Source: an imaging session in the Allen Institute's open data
# Seventeen listeners: where one neuron's burst goes in motor cortex

When an excitatory neuron in this patch of mouse motor cortex was made to fire a burst, most of the surrounding cells became slightly quieter. A few did the opposite, strongly and repeatedly, and they were the same few for many different stimulated neurons. Seventeen of 526 active cells received 96% of the reliable excitatory links that reached beyond the immediate neighbourhood of the stimulus. I call them listeners.

The listeners were a group in another sense too. From time to time, probably when the mouse stirred, they surged in unison across more than 700 µm of cortex, more than twice the distance over which single neurons usually reached them. They behave like somatostatin interneurons, although no marker confirms it. Their inputs barely changed across a short learning task in which one other neuron abruptly more than tripled its activity at the start of each trial. All measurements here come from one session in one mouse.

## The circuit and the experiment

Layer 2/3 of motor cortex contains sparsely firing excitatory pyramidal cells and a minority of inhibitory interneurons. It is known from other cortical areas that one pyramidal cell rarely makes another fire. Interneurons are easier to recruit. Parvalbumin cells can answer a single spike, whereas the synapses onto somatostatin cells start weak and strengthen during a train of spikes (Jouhanneau and colleagues, 2018).

The mouse was an eight-month-old female in her 22nd logged session. Her glutamatergic neurons were genetically targeted with the light-gated channel ChRmine. A virus supplied a calcium indicator to neurons regardless of type, so interneurons should have been visible without being light-sensitive. The microscope imaged one plane of primary motor cortex, 140 µm deep, 58 times a second. Activity is given as the percentage change in a cell's brightness. Distances assume a field of about 830 by 420 µm. The recorded scale is twice that, but would make cell bodies an implausible 27 µm wide.

For 20 minutes a laser stimulated 51 chosen cells in turn, for 82 ms each and about 21 times apiece. Fifty responded, with a median brightening of 237%. The light typically also activated one or two visible neighbours within 30 µm, so most stimuli really drove a tiny cluster. Only cells more than 40 µm away count below as receiving its influence.

Three minutes of rest followed, then six minutes of a brain-computer interface task. Each trial began with a tone and the withdrawal of a water spout. The brightness of one "conditioned" neuron then moved the spout back towards the mouth, with ten seconds allowed. Finally the stimulation map was repeated.

## Excitation converges on three percent of the cells

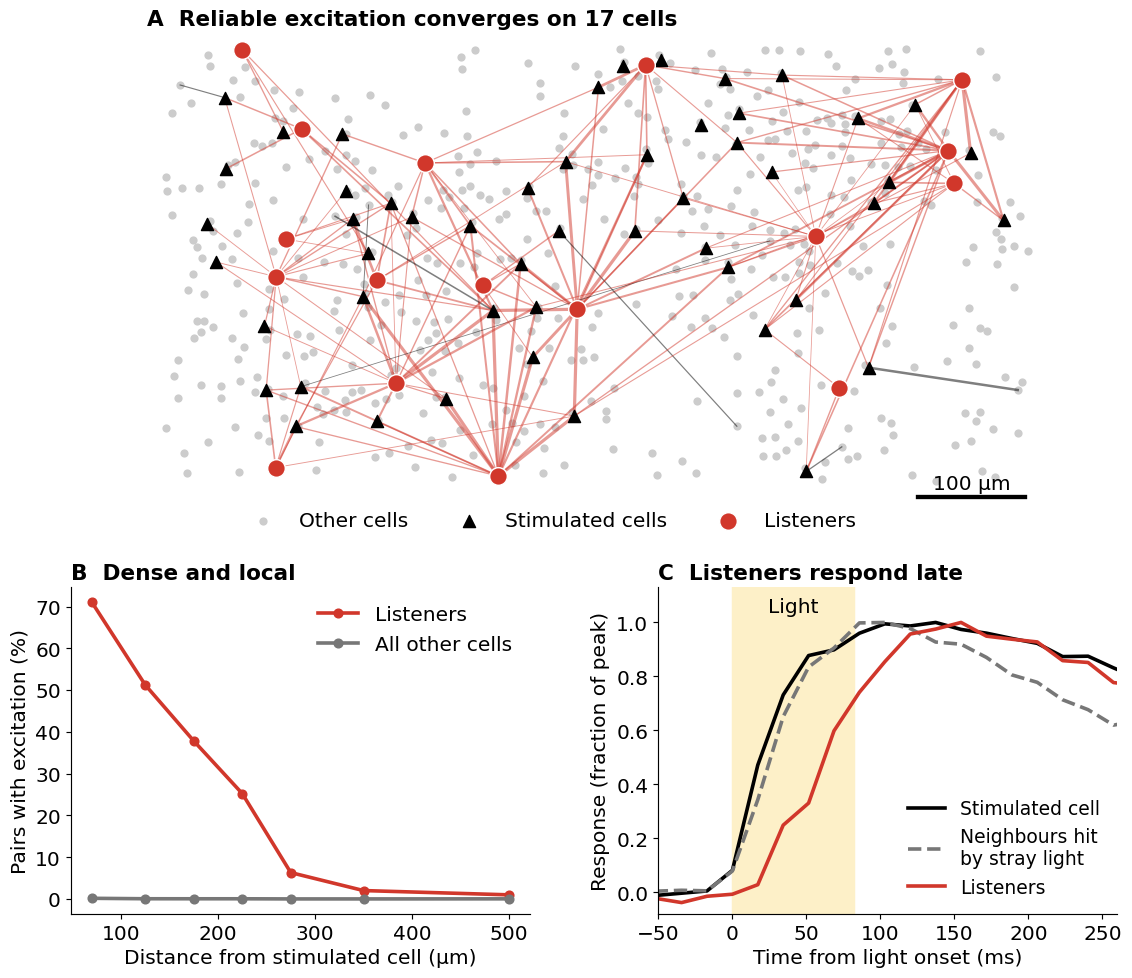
Among about 26,000 pairings of a stimulated site with a distant cell, 194 showed clear excitation in the first map, where chance would give about eight. Of these, 169 appeared again in the second map, and 162 of those ended on the 17 listeners (panel A). A listener is a cell excited from at least three sites in the first map. Fifteen of the 17 qualified again in the second. About six faint or irregular profiles, not counted among the 526 cells, behaved similarly, so 17 is probably an undercount.

The typical listener answered nine different sites, and one answered 18. Seen from the sending side, 48 of the 51 sites drove at least one listener, and the typical site drove three. The median response was a 40% brightening and the largest was about 200%.

This pathway was dense and local (panel B). A listener responded to 71% of sites 40–100 µm away, 45% at 100–200 µm, 16% at 200–300 µm and 1% beyond. For all other cells together, only five of 7,523 pairings within 200 µm showed repeatable excitation.

Stray light is an unlikely explanation. Stimulated cells reached half their peak about 20 ms after the light came on, and neighbours caught at the edge of the beam did so at about 25 ms. Listeners took about 60 ms (panel C). The 42 target cells that were also active enough to count among the 526 were never reliably excited from a distant site, although such cells are the ones known to respond to light. Nor did listeners obviously need a cluster of inputs: the few sites with no visibly co-activated neighbour drove about three listeners each, as the others did.

A 40 ms lag is long for one synapse. Slower calcium signals in the listeners could contribute, but the lag suits a synapse that needs several spikes to build up strength. That points to somatostatin cells. In anaesthetised visual cortex, bursts in one pyramidal cell recruited about 29% of nearby somatostatin cells and under 2% of pyramidal cells (Kwan and Dan, 2012). A later study there, which included awake mice, found no clear recruitment of interneurons (Meyer and colleagues, 2018). This awake motor cortex resembles the first result.

One observation does not fit neatly. Targets that brightened more drove listeners less (rank correlation −0.44). Brightness may be a poor guide to spike number when different cells are compared.

## The rest of the neighbourhood is suppressed

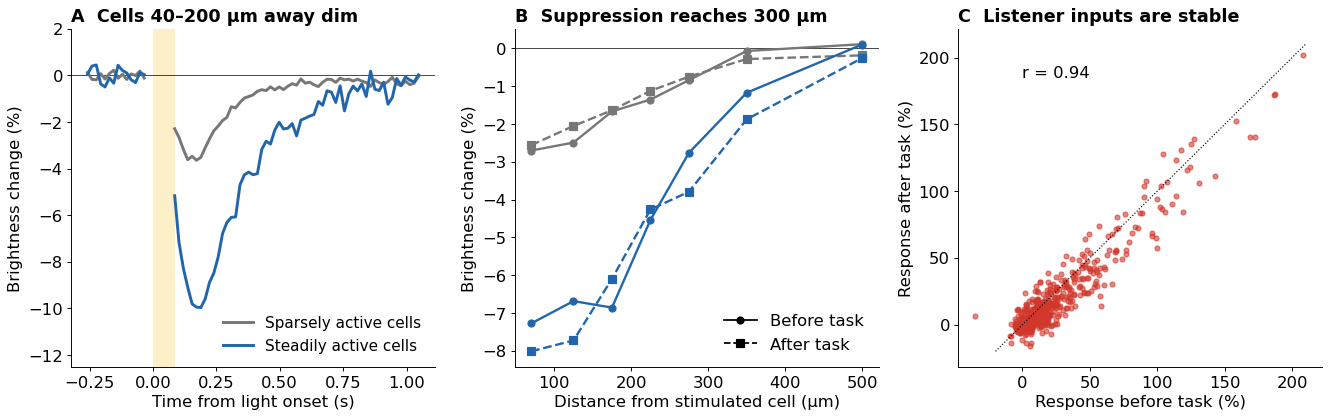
Leaving the listeners aside, the average effect on cells 40–200 µm away was negative at every one of the 51 sites. The dip was deepest about 170 ms after light onset and had largely recovered by 600 ms (panel A).

It was clearest in 46 cells that were about twice as bright as the rest and fluctuated continuously, as steadily firing neurons do. They dimmed by 7% on average over the first half second, and by 10% at the trough. The effect was negative in 45 of the 46. The remaining 463 cells, most of them sparsely active, dimmed by 2%. When one of these happened to be active already, it lost about 8% beyond its usual decay. A calcium signal can only reveal inhibition when there is firing to remove, so the steady cells may simply be the best gauges of an inhibition that everyone receives.

Suppression faded at about 300–400 µm, slightly beyond the range of listener recruitment, and had the same shape in both maps (panel B). The tissue between cell bodies dimmed by well under 1%, which argues against an optical side effect.

The probable mechanism is a two-step loop in which a pyramidal burst recruits listeners and listeners inhibit the neighbourhood. The direct evidence for the second step is modest. Sites that drove listeners harder in one map produced deeper suppression in the other, with correlations of about −0.3. That fell to −0.24, no longer significant, after allowing for the size of the direct response and the number of cells hit. From one stimulus to the next the relation was only −0.12. Unseen interneurons above and below the plane probably supply much of the inhibition.

## Each listener keeps its own set of inputs

The strengths of 448 site-to-listener pairings within 300 µm correlated at 0.94 between the two maps, taken about 35 minutes apart (panel C above). Distance was only part of this pattern. After allowing for distance, for generally strong senders and for generally sensitive listeners, the correlation was still 0.89. Particular sites drive particular listeners, as expected if each link reflects a specific set of synapses.

The pathway showed little fatigue. When a site happened to be stimulated twice in 1.1 seconds, the target's second response was 11% smaller than usual, but its listeners responded at full strength. They also held steady through the first 20 minutes of mapping.

After the task, listener responses were 18% smaller and the targets' own responses were 16% smaller. The image dimmed considerably during that map, apparently because the water under the objective was running out, so the shared decline should not be read as synaptic weakening. Beyond it, 13 of 175 listener links changed more than noise would predict, seven upward and six downward. These could reflect either plasticity or small shifts in which cells the beam reached.

## Listeners surge as one and act locally in between

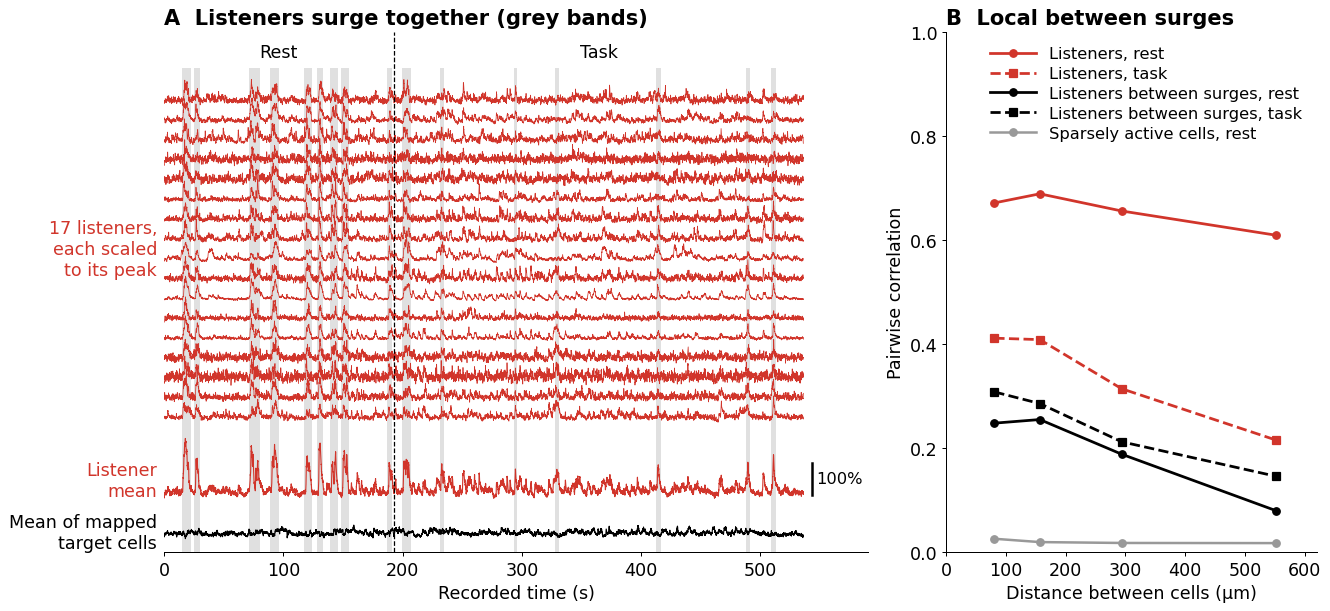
The listeners were identified only by their response to stimulation, yet their natural activity also marked them out. At rest, the average pair correlated at 0.65. Pairs of steadily active cells correlated at 0.11, and pairs of sparsely active cells at 0.02. Nine times in three minutes the listeners surged together, more than doubling in brightness for roughly 1.5 to 4 seconds (panel A).

Distance hardly mattered. Listeners less than 200 µm apart correlated at 0.68, and those more than 400 µm apart at 0.61 (panel B). The local neurons shown to drive them did not seem to cause the surges. The average activity of the mapped targets was unrelated to the listeners' (0.05), and a strong link from a target did not make the pair more correlated at rest. Other local cells may contribute, however. Another 29 followed the surges closely, and largely through them the sparsely active population as a whole tracked the listeners (0.49).

Surges tended to coincide with small movements of the brain (correlation 0.44), which suggests that the mouse was stirring. They were not just an image artefact, since the listeners still correlated at 0.56 after motion and background fluorescence were accounted for. My guess is a widespread input tied to movement or arousal, such as acetylcholine. No pupil or body measurements were available to test this.

In the task, surges were smaller and rarer: seven in almost six minutes, most of them short of a doubling. Correlations fell to 0.41 for nearby listeners and 0.22 for distant ones. The difference lay in the surges alone. Between them, nearby and distant listeners correlated at 0.25 and 0.08 at rest, and at 0.29 and 0.15 in the task, an equally steep fall with distance. The same cells thus seem to have two sources of drive: an intermittent global one, and a local one present in both states, plausibly the pyramidal inputs that neighbouring listeners share.

## The conditioned neuron switched on after the task became harder

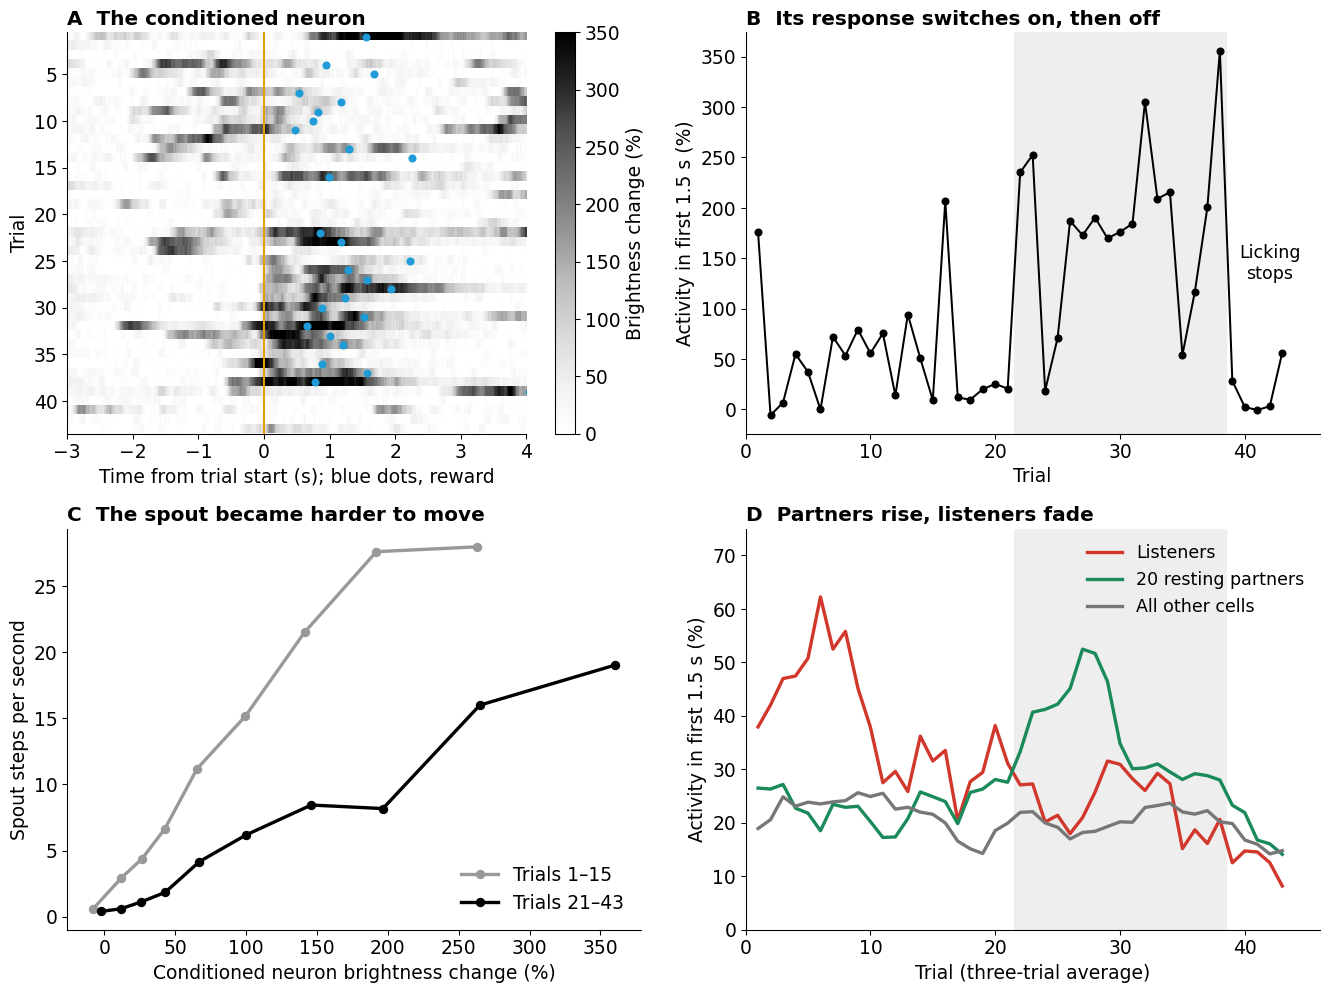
The mouse was rewarded on 40 of 43 trials, including the first 39, so her success rate shows no learning. The opening trials demanded nothing new. At the initial sensitivity of the spout, the conditioned neuron's ordinary resting activity would have earned water in nearly every ten-second stretch.

Then the spout became harder to move (panel C). With the neuron at two to three times its baseline brightness, the spout took 21 steps per second in trials 1–15, 14 in trials 16–20 and eight thereafter. No such change is logged, but the experimenter probably raised the requirement. At the later setting, resting activity would have succeeded only about half the time.

Trials 17–21 each began with the neuron nearly quiet, and the median time to bring the spout within reach rose from its early 1.3 seconds to 4.9. On trial 22, under three minutes into the task, the neuron switched to large bursts at the start of the trial (panels A and B). Its activity in the first 1.5 seconds averaged 51% over trials 1–21 and 183% over trials 22–38. It exceeded 100% on two of the earlier 21 trials and on 14 of the later 17. The spout again arrived in 1.2 seconds.

The change involved timing as well as size, for over whole trials the neuron's activity only about doubled. Early on, it was as active just before a trial as just after its start. Later it was four to five times more active after the start, although this task normally waits for the neuron to fall quiet before beginning a trial. Its increase was the largest of all 526 cells, while the population average stayed flat. None of 1,000 random time shifts of its activity produced so large a step, and brain motion explained less than a tenth of it.

Selective increases in conditioned neurons are the known outcome of this task (Daie and colleagues, 2026, preprint). Here the increase was abrupt and came after a run of slow rewards. That suggests an experienced mouse finding a workable action or internal state, though one sequence of events cannot show that the harder setting caused it.

## Existing partners joined in, and the listeners faded

At least a third of all cells varied reliably with the phase of the trial, most often peaking around the reward. Their preferences largely persisted. The pattern across cells correlated at 0.55 between early and late trials, against 0.67 for random halves, so there was real but limited reorganisation.

Part of that change was predictable beforehand. The 20 cells most correlated with the conditioned neuron at rest, though only at about 0.2, raised their trial-start activity from 23% to 37% (panel D above). Most increased, but about half carried nearly all of the rise. These partners were scattered, at a median distance of about 340 µm. Cells within 100 µm of the conditioned neuron showed no average change. The mouse therefore seems to have engaged an existing, loose and dispersed group, perhaps cells tied to the same movement. The partners then fell back, from 44% in trials 22–30 to 28% in trials 31–38, while the conditioned neuron stayed high. This could be the beginning of a more selective solution, but it rests on few trials.

The listeners went the other way, from 48% in the first ten trials to 24% in trials 22–38. Somatostatin cells in deeper motor cortex also fade with lever practice, but over weeks, and not when that task is made harder (Lee and colleagues, 2026). It is tempting to think that fading inhibition released the conditioned neuron, since trials with quieter listeners had larger bursts (correlation −0.33). However, the decline was well under way before the switch, and within the periods before and after it the relation all but vanished (−0.11). Settling arousal would explain the decline equally well.

## The new response left no detectable trace

In the last five trials the mouse seemed to lose interest. She licked only twice at each of her two rewards, compared with 13 or 14 times in a typical earlier trial. The conditioned neuron's trial-start activity collapsed at the same point, to 18%, and all three failures fell in this stretch. Whatever the reason, the start of a trial was not by itself enough to produce the burst.

The second map showed nothing special about the neuron. Its response to light was 87% of its earlier value, close to the 84% typical of all targets. It was spontaneously active 9% of the time, against 8% before. No site excited it in either map, and nearby sites suppressed it by 8% in both. Stimulating it changed its 20 partners by about +4% before the task and −1% afterwards, a difference within the noise.

Comparing maps from one day to the next, Daie and colleagues did find learning-related changes in local connectivity. Six minutes of training and 51 sites could easily miss those, particularly changes too weak to alter firing. For this session, the simplest account is that an input dependent on the mouse's engagement drove the conditioned neuron and its partners. Meanwhile the strongest measurable local pathway, from excitatory cells to a few listeners, stayed much as it was.

